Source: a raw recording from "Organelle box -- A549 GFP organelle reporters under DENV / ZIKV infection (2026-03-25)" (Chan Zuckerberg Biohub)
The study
Live A549 human lung adenocarcinoma cells, each well carrying one GFP-tagged organelle marker (NPM1, H2BC21, ACTB, SLC3A2 or G3BP1), are imaged in 3D every 6 h on a spinning-disk confocal, in two uninfected wells, one dengue-infected well and one Zika-infected well.

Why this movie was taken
It is one of 8 ACTB fields from the Zika well (D3), in a collection that records organelle markers and cell morphology with and without virus; it was not chosen for what it shows. Left: GFP-tagged ACTB (actin cytoskeleton marker), a maximum projection that may not span the whole cell depth, reduced in size, shown with gamma 0.7; the brightest parts can saturate. Right: label-free phase of the same field, one plane. 0.353 µm per pixel. Four frames, at 0, 6, 12 and 18 h after the first; filming began a few hours after virus was added, and the dose is not given. No channel reports which cells are infected. Cells can move, divide or detach unseen between frames. No correction for bleaching, drift or focus. Fields of one well may overlap and are not independent replicates.

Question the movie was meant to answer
Do GFP-ACTB distribution and brightness, cell shape or cell number change over 18 h in a Zika-exposed well, and if so, how and in which cells?

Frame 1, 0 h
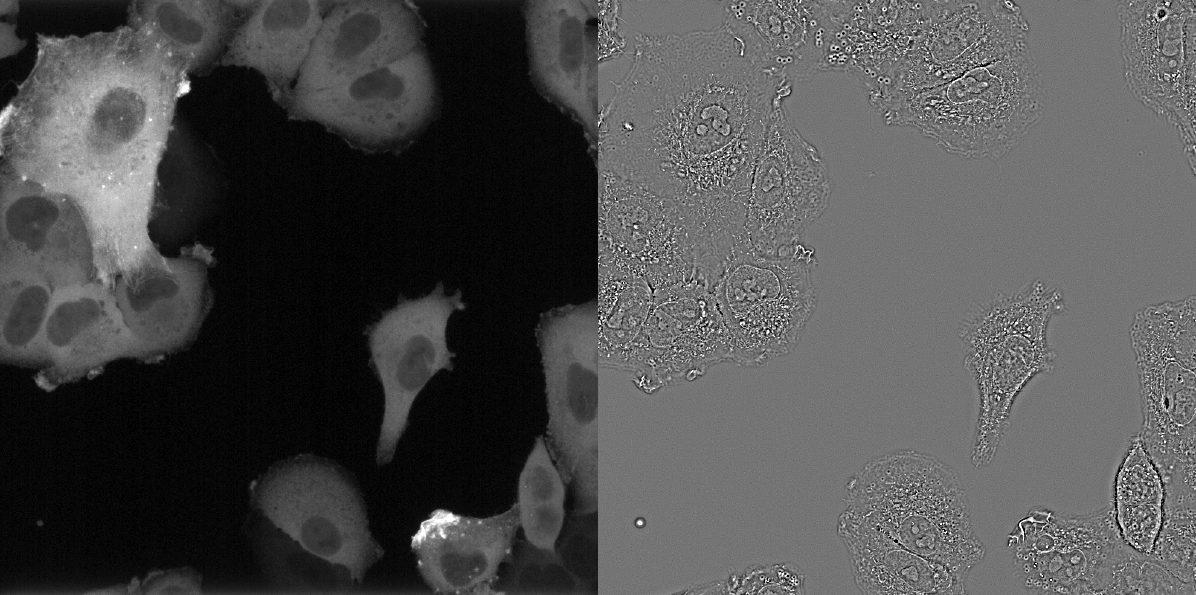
These A549 lung epithelial cells carry GFP-tagged β-actin, which cycles between soluble monomers and filaments. The filaments push out the cell edge, bear tension and brace contacts with neighbours. Zika replicates on ER membranes, and in other work it disrupts stress fibres, for example in Sertoli cells (PMC8379325), and can kill cells. The series asks whether actin, shape or cell number change over 18 h in a Zika-exposed well. Nothing here marks infected cells, and a few hours after virus addition many of those infected would probably still be early in the replication cycle.

At this point the cells are well spread and sub-confluent, forming islands around open substrate. Most GFP-actin is diffuse in the cytoplasm, consistent with a large monomer pool plus unresolved filaments, and nuclei are darker. Assembled actin stands out in ruffle-like patches at free margins, most strongly in one cell in the lower cluster, and in fine fibres where the large bright cell tapers against its neighbours. That cell also holds small actin puncta, possibly endocytic. A lone cell is polarised, with a ruffled broad end and a narrow tail, as in migration. The narrow spindle beside the lower cluster holds two stacked nuclei with a line of GFP-actin between them, so it is probably a recent daughter pair; its sharp phase outline fits a thicker, less spread shape.

GFP level differs greatly: the cell beside the large bright one is obvious in phase but nearly unlabelled. Such variation probably reflects tag expression, so brightness alone cannot indicate infection.

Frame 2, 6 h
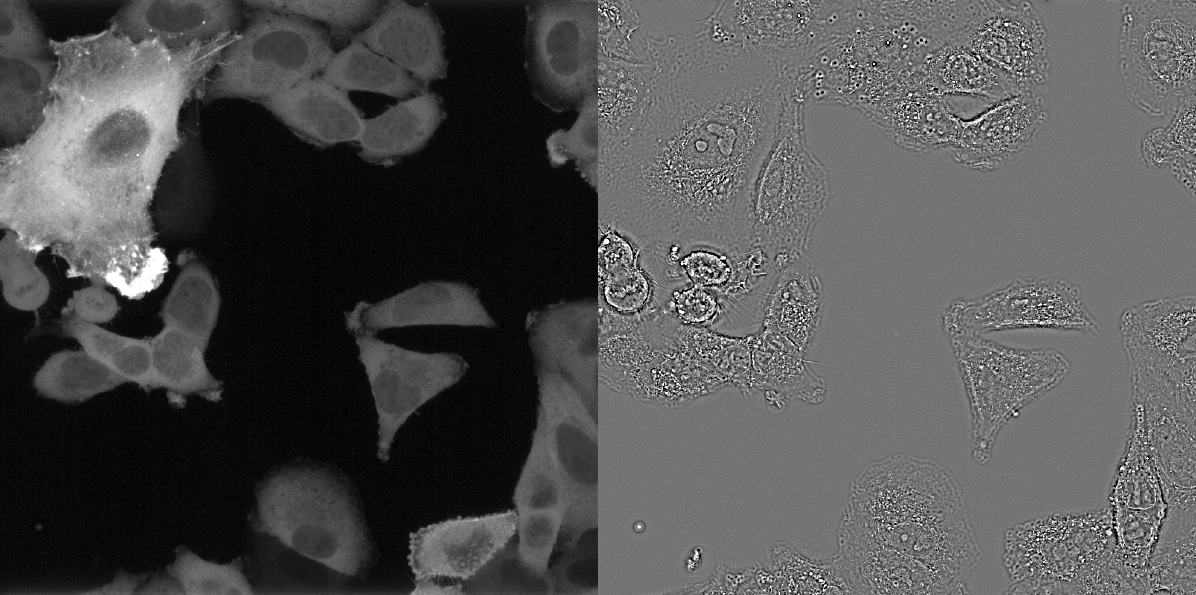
Most of this interval looks like proliferation and migration rather than virus-induced collapse. The lone migrating cell is replaced by two smaller cells still touching at one corner, and the two broad cells in the upper island by four with a gap between them; both changes most simply fit divisions completed between frames. The spindle's two stacked nuclei persist, in keeping with a daughter pair that has not yet spread.

The large bright cell has lost its tapered contact with the cluster below and built a dense actin ruffle there, with retraction fibres or filopodia elsewhere. Membrane-driven Arp2/3 branching probably supports this ruffle; saturation hides its true intensity. The lower cell has exchanged its ruffle for fine spikes around its margin, so these assemblies turn over within hours.

Beside the bright cell, four bodies are rounded and sharply outlined in phase, arranged as two touching pairs. In the members whose GFP-actin is not hidden by the bright cell, a central area holds less actin, as expected where separating chromosomes exclude it. These are therefore probably two sets of daughters finishing mitosis, which is ordinary growth and says nothing about infection; nothing stains the chromosomes, so early death is unlikely but not excluded.

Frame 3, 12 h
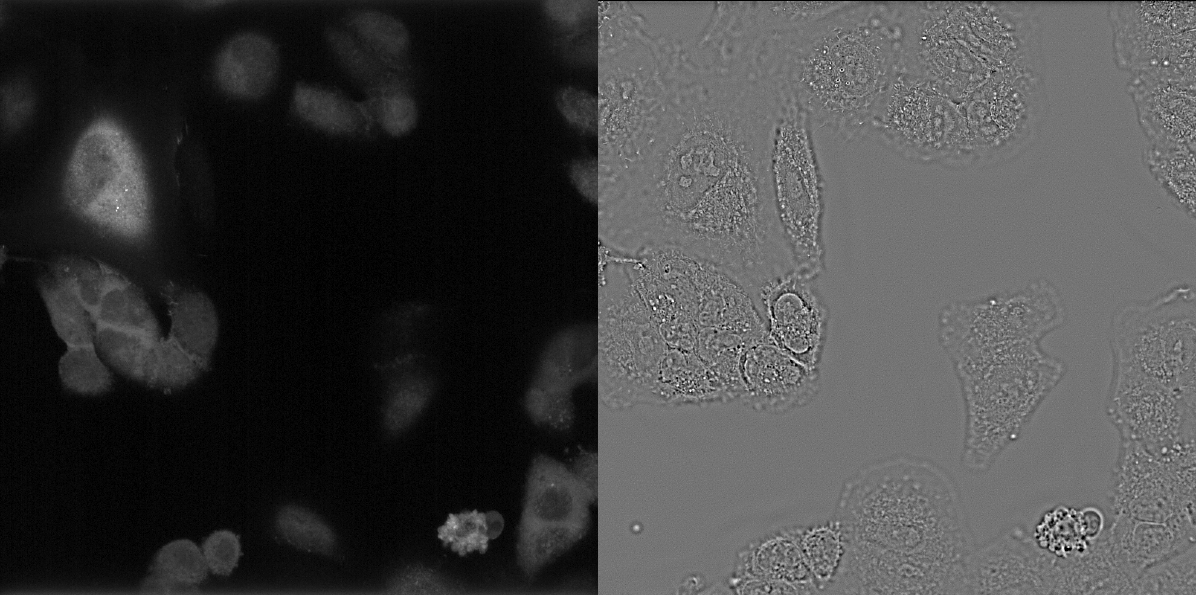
The apparent collapse of GFP-actin is mostly optical: phase shows most cells still broadly spread, while the projection now seems to sample higher in the culture, catching domed cell bodies and missing thin lamellae. Neither actin loss nor the fate of the bright cell's basal ruffle can therefore be read here.

Phase still supports real changes. The central daughters and the upper-island cells have closed their gaps, probably by spreading and renewing contact. The paired rounded bodies beside the bright cell have given way to flattened, crowded cells, as expected of daughters respreading after mitosis. Two small rounded cells at the lower margin may be a recent division pair. The nearly unlabelled neighbour has narrowed.

At the site of the spiny, actin-rich cell there is now a shrunken, granular body about 20 µm across, with knobbly blebs and one large clear bleb. It is probably a dying cell, with contracting cortical actin driving the blebs. It need not be the spiny cell: spread-cell texture continues beside and below the body in phase, and diffuse GFP glow there suggests a flat cell lying beneath the projection. Which cell died is therefore unknown, and Zika and ordinary cell death are both possible causes.

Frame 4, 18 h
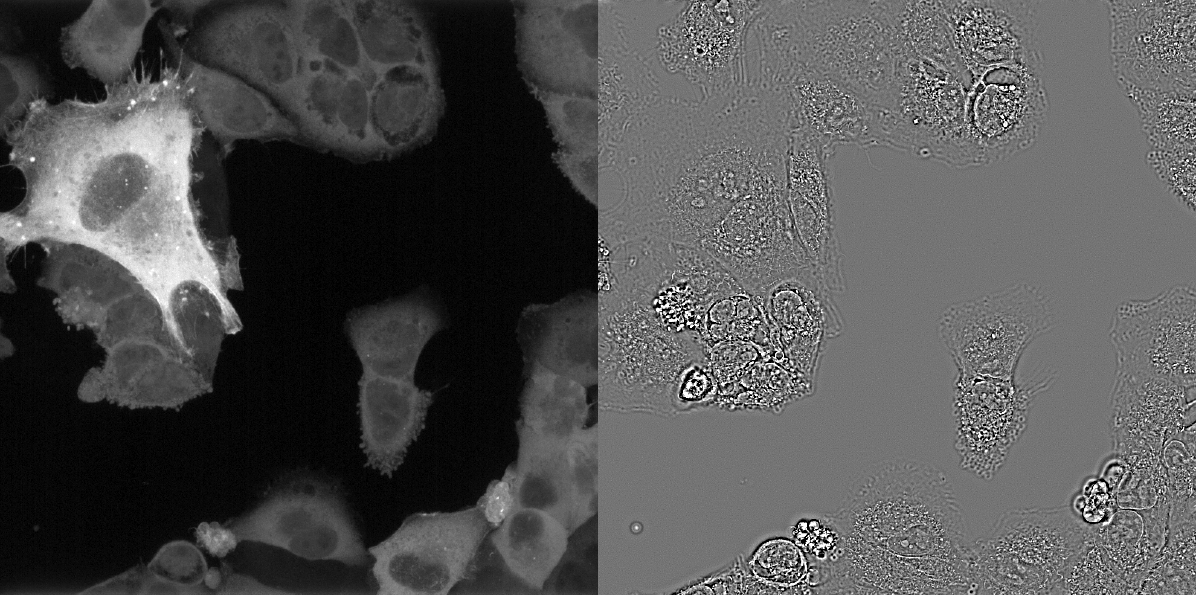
Signs of stress or death have spread to a few more cells, while most remain attached and spread. With basal detail visible again, the large bright cell still has its broad actin-rich body, confirming that the 12 h loss was mostly optical. It has regained contact with the lower cluster through two actin-rich prongs around one neighbour, while filopodia or retraction fibres line its opposite margin.

Some cells have also reorganised inside. One broad cell at the lower margin now has an actin-poor zone about 12 µm across against its nucleus, with granular phase texture and no nucleoli; its GFP is near the nuclear level, and no such zone was present at 6 h. The bright cell has a fainter one. In Zika-infected A549 cells, viral replication membranes cluster on one side of the nucleus (PMC13288479), so this is a candidate replication compartment, but Golgi or other organelles could also exclude actin. In the upper island, GFP-poor pockets surround a rounded cell, one a sharp crescent in phase: probably vacuoles or fluid-filled clefts.

In the cluster below the bright cell, a granular, knobbly body and a small rounded one have appeared. The lower central daughter has narrowed and become granular and knobbly-edged, suggesting retraction and blebbing, while its sister stays flat. The blebbed body near the right-hand group is probably the earlier corpse, displaced; a spread cell of similar GFP level still occupies the spiny cell's site, so that cell probably survived. Another corpse replaces one of the small rounded pair. Zika cytopathic effect is plausible, but infection is unmarked.

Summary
A549 cells recycle β-actin between monomers and filaments, which drive protrusion, carry tension and support contact with neighbours. At 0 h, spread cells held mostly diffuse GFP-ACTB, with ruffles at a few free margins. By 6 h, a lone polarised cell and the broad upper-island cells had been replaced by smaller cells, probably daughters. Two pairs of rounded bodies, probably finishing mitosis, lay beside the large bright cell, which had built a dense ruffle. By 12 h, the central daughters had closed their gap and spread cells occupied the site of the rounded pairs; a blebbing, probably dying body had also appeared over the spiny cell, which itself probably survived. At 18 h, more granular, knobbly or blebbed cells were present, GFP-poor pockets had opened in the upper island, and at least one cell had gained an actin-poor, granular zone against its nucleus, while most remained attached. The large bright cell bracketed a neighbour with two actin-rich prongs.

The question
Partly answered. Actin was rearranged in individual cells (ruffle at 6 h, prongs and juxtanuclear exclusion at 18 h), without a redistribution shared by all. Brightness gives no reliable trend: the 12 h dimming is mostly optical and largely reverses at 18 h, and the brightest areas saturate. Shape changed through probable division and respreading (0 to 12 h), then through blebbing, retraction or pocket formation in a minority (12 and 18 h). Cell number probably rose locally by 6 h, but cells may cross the field edge or detach unseen, so net change is unclear. Strongly textured phase, a crude index of rounding, granularity and pockets, rose from about 3% to 11% of this field between 0 and 18 h. It also rose in two other fields of the Zika well (9 to 22% and 10 to 32%) but not in three uninfected fields from two wells (8 to 6%, 11 to 5%, 8 to 6%). The late deterioration is therefore associated with the Zika well, but there is only one such well, focus varies and infected cells are unmarked, so no single cell's change can be attributed to virus.

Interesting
1. By 18 h a broad cell at the lower margin excludes actin from a granular zone, about 12 µm across, beside its nucleus; the bright cell does so less strongly. Zika gathers ER into perinuclear replication compartments (PMC10754076), which cluster on one side of the nucleus in A549 cells (PMC13288479), but the Golgi region or other organelles could look similar. The zone is clear, its identity a guess. Staining dsRNA or NS3 with ER and Golgi markers, in both wells, would test this.

2. The probable central sisters diverge: at 18 h one is narrowed, granular and knobbly-edged, the other flat. They may differ in viral load or stress, or one may be rounding for division. Divergence is clear, kinship probable, cause unknown. Imaging every few minutes, then staining for viral E protein, cleaved caspase-3 and phospho-histone H3, would separate these.

3. At 18 h, phase shows a sharp crescent beside a rounded cell in the upper island. GFP there is about 40% of nearby cytoplasm but well above bare substrate, arguing against a gap open through the whole cell layer, though out-of-focus haze may contribute. It could be a vacuole, a fluid-filled cleft or early cell-in-cell engulfment; Zika causes ER-derived vacuoles in some other cells (reviewed in PMC9555206). Confidence is low. Membrane-labelled 3D imaging with viral staining, in both wells, would distinguish them.

